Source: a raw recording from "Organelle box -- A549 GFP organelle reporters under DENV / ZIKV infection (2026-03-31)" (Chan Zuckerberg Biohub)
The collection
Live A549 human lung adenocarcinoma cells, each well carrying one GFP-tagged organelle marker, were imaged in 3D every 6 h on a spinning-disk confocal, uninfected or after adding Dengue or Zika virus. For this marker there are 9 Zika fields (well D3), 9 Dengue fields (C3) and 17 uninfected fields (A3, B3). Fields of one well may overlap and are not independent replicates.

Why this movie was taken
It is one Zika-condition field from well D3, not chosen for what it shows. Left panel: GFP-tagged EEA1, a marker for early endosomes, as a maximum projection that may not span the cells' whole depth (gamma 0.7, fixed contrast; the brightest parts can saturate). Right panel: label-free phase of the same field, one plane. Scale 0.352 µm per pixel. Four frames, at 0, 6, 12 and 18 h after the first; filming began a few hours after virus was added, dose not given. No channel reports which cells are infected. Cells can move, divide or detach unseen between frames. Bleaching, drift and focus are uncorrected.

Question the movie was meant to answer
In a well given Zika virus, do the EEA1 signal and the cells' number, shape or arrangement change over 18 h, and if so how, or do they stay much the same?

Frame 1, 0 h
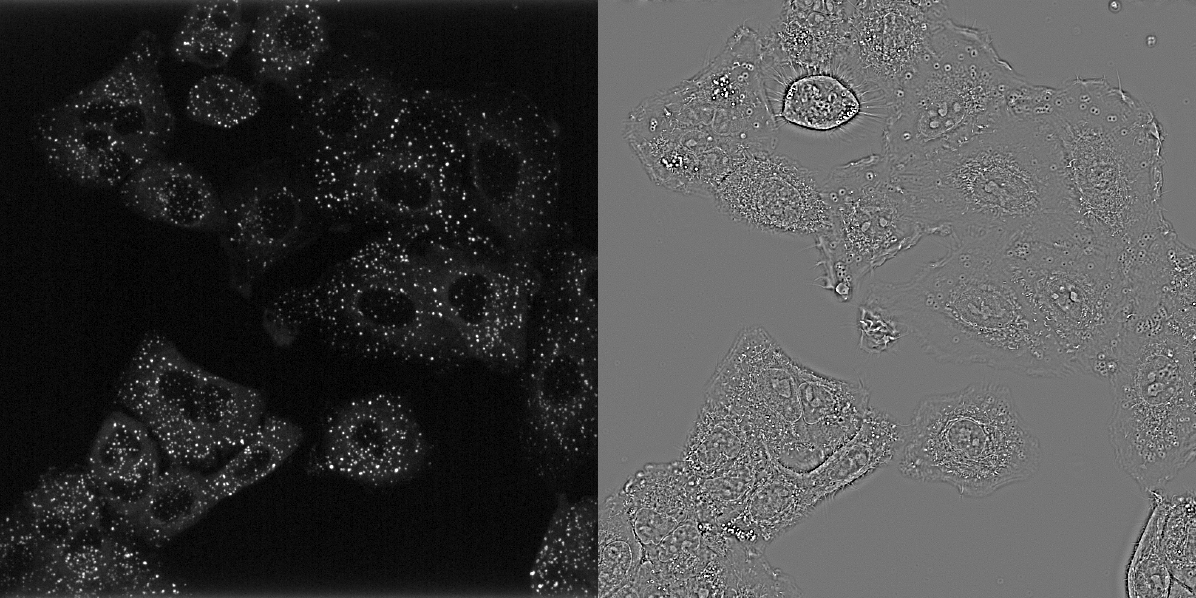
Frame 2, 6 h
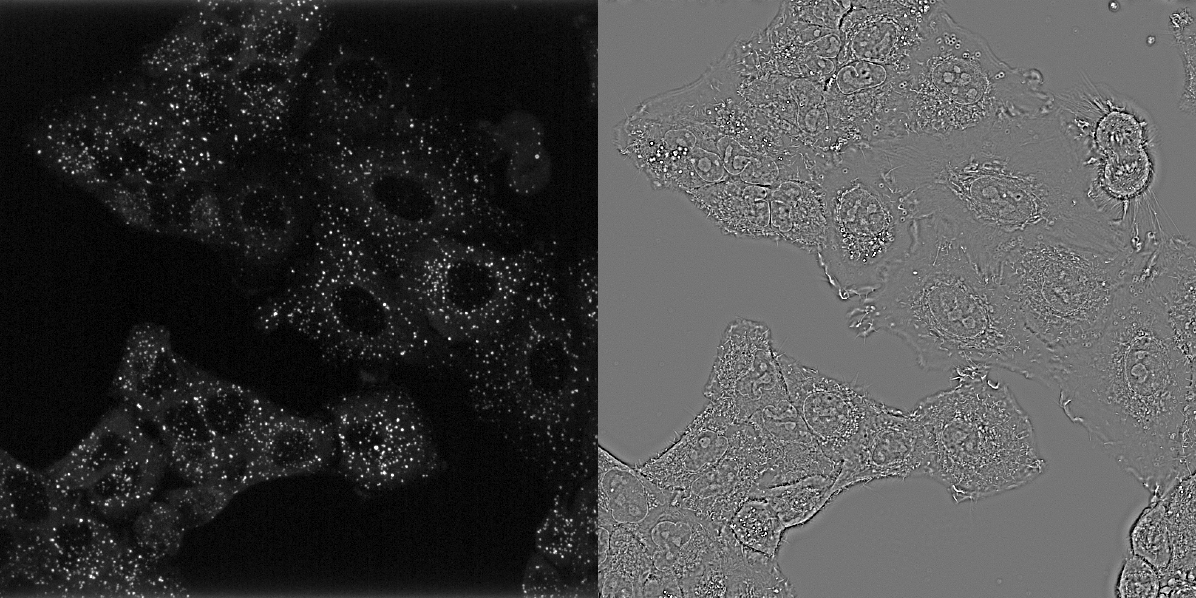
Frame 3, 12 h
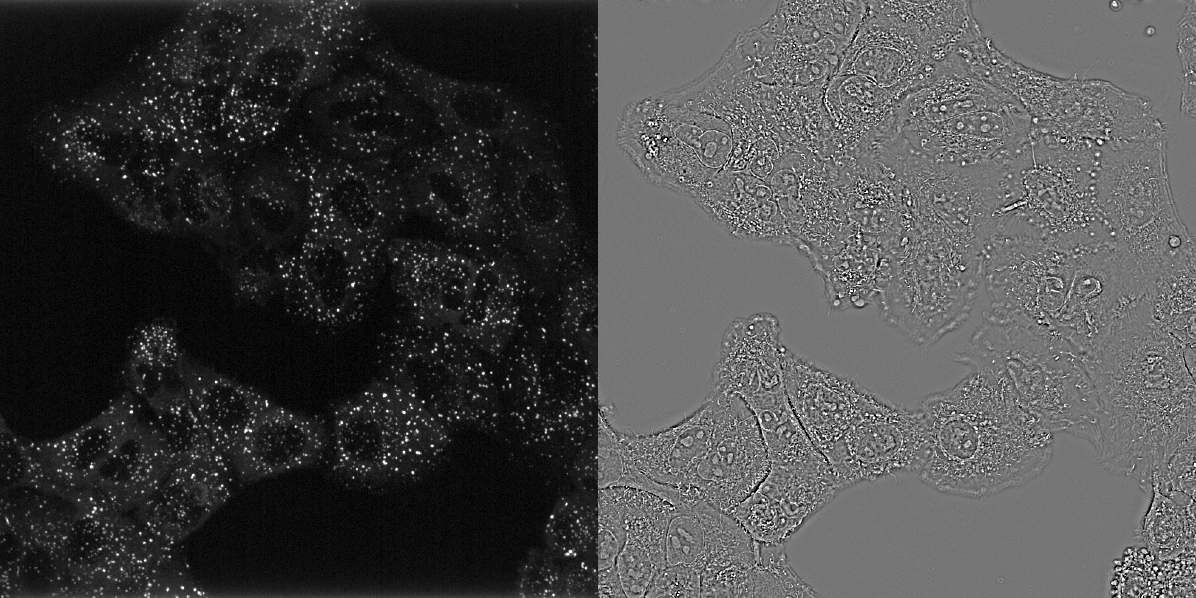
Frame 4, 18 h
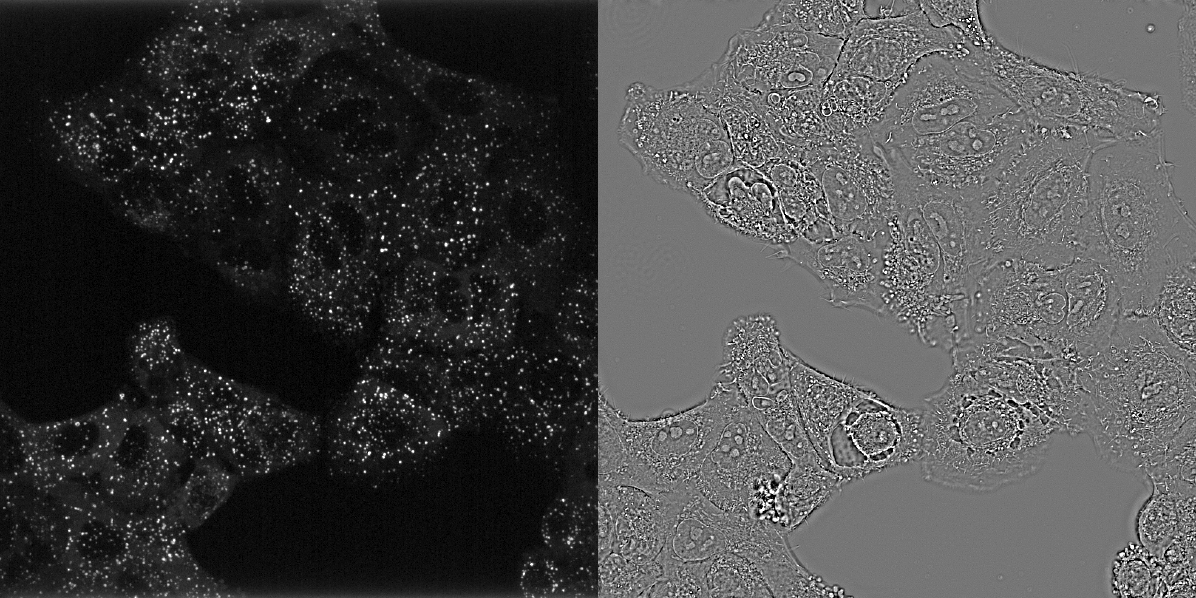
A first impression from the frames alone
Large compartments appear within 6 h, mostly close around nuclei, without EEA1 outlining them. Seen: the phase images show ordinary nuclear surrounds in the lower two cells at 12 h and large compartments in all four cells at 18 h. The once-lone cell has a ring of small vacuoles around its nucleus, its neighbour has a large crescent against its nucleus, and the upper pair has irregular compartments. EEA1 stays on small, separate puncta with no matching rim. Established: Zika remodels the ER, and ER swelling with paraptosis-like death has been reported for Zika. Inference: the position against the nucleus fits dilated perinuclear ER or nuclear envelope lumen better than fused early endosomes. Late endosomes or macropinosomes that have lost EEA1 also remain possible. The bead ring and the single crescent could be an early and a merged stage of one process, or two different processes.

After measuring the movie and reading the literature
Late vacuoles around nuclei in Zika-exposed cells
In one field of a Zika-treated well, two of the four cells pointed out clearly, and a third probably, showed large clear spaces around or against the nucleus at 18 hours but not at 12, without a continuous coat of the early-endosome marker; virus involvement is untested, and similar vacuoles are already described for Zika.

What cannot be tested comes first. No channel marks infection, ER or late endosomes, there is one well per virus, and scoring was by eye and not blind. So cause and membrane identity are untested.

What is seen: of the four cells named, two clearly have new compartments at 18 h, one probably, and one is doubtful. The cell bridging the islands gains a broken ring of lumens; its neighbour at the tip gains clefts hugging a nucleus-sized body and one smooth crescent of about 83 um2. Dark segments in fixed boxes rise from 0 to 10 (bridge), 0 to 11 (tip) and 0 to 12 (upper pair) between 12 and 18 h. Background noise in phase is flat, so display scaling did not make them. A lumen lying outside the single phase plane at 12 h could sharpen the apparent onset.

That count supports timing within these cells, not a Zika effect: boxes with as many segments occur in both uninfected movies, the Dengue movie and other Zika movies, mostly at rounded cells or debris.

The position argument for the nuclear envelope fails in the clearest cell. All eight measured beads lie 2.0-8.4 um outside the fitted nuclear outline, around a granular perinuclear zone. Swollen ER at that border fits; so do late endosomes. For the tip and upper-left cells, gaps between cells are a serious rival, because a mitotic cell in another Zika field is flanked by a very similar crescent outside the cell.

EEA1 forms no continuous rim by eye. Random shifts suggested slight enrichment beside compartments, but rotating the image about the nucleus removed it for the bridge cell (46th percentile) and left the tip cell unremarkable (87th). The EEA1 image is a maximum projection, so a rim in one plane could be buried under other puncta; absence of a thin coat is not proved.

Among other movies, 0 of 2 Zika fields show a clear copy and one shows a possible one; 0 of 2 uninfected fields show a large ring or crescent, though one has small dark beads beside a nucleus; the one Dengue field has a cell packed with vacuoles arranged differently.

The record reports none of this and has no paper. The nearest source opened, a review, describes ER-derived vacuoles and paraptosis-like death in Zika infection; the original could not be opened. Vacuolation is also reported in myoblasts and neural progenitors. What remains new is a single standoff ring in one cell. Infection-associated ER vacuolation is my leading reading at about 45%. The SEC61B wells of the same experiment and the phase stacks are the obvious next look.

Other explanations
(a) Late endosome, lysosome or macropinosome swelling without EEA1 (~20%). For: smooth lumens; beads stand off the nucleus. Against: no positive evidence; EEA1 rim enrichment vanishes under the rotation null in the bridge cell (46th percentile).
(b) Extracellular gaps around a rounding, retracting, overlapping or engulfed cell (~22% overall; about even for the tip cell and upper pair, unlikely for the bridge cell). For: a mitotic cell in ZIKV_0 at 18 h (540,410) is flanked by a very similar smooth crescent outside the cell; upper-right dark lines follow cell borders. Against: the tip ring is about nucleus-sized and EEA1 puncta lie in cytoplasm beyond it.
(c) Sporadic stress vacuolation unrelated to virus (~10%). For: dark beads and cluster in uninfected1_4, non-repetition in two Zika fields. Against: no large ring or crescent in two uninfected fields.
(d) Optical, focus or display artefact (~3%): flat background noise, normal neighbours.

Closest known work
Nearest opened: PMC6971992 (review, passages opened). It reports, citing Monel 2017, time-lapse and electron microscopy of extensive ER-derived vacuoles in Zika-infected cells, ending in paraptosis-like death. Same: late large vacuoles in Zika-exposed cells. Differs: infection and ER origin established there.
PMC5470047 (Monel 2017 itself): not in the open collection, so whether it shows perinuclear rings or tests EEA1 is unknown to me.
PMC7508361 (passages opened): Zika-infected myoblasts, strong vacuolation and nuclear alterations at 48 h; differs in cell type and fixed electron microscopy.
PMC9555206 (passages opened): vacuoles in Zika-infected neural progenitors; differs in cell type.
PMC10754076 (opened; terms vacuol/EEA1/A549/dilat gave no match; abstract): flavivirus gathers ER into perinuclear replication compartments; no lumens.
PMC10264389 (passages opened): drug-induced ER stress swells the outer nuclear membrane; no flavivirus in passages read.
PMC9431523 (passages opened): Zika cytopathic effect in A549 by impedance; no vacuole passage.
Left as new: only the ordered standoff ring in one A549 cell with no EEA1 coat found.

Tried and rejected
First dark-blob thresholds missed the visible vacuoles, so that null was discarded. Looser settings found them, and the Dengue cell, but also mitotic edges, debris and droplet clusters; the sliding-box test confirmed non-specificity, with >=10 segments in both uninfected movies. So no vacuole rate is given. EEA1 enrichment near compartments was rejected as perinuclear crowding for the bridge cell after the rotation null. Loss of the nuclear GFP shadow in the tip cell was not supported by the radial profile. Nuclear-envelope lumen was rejected for the bead-ring cell. The dark cluster at (170,495), 18 h, looks like debris and was not counted.

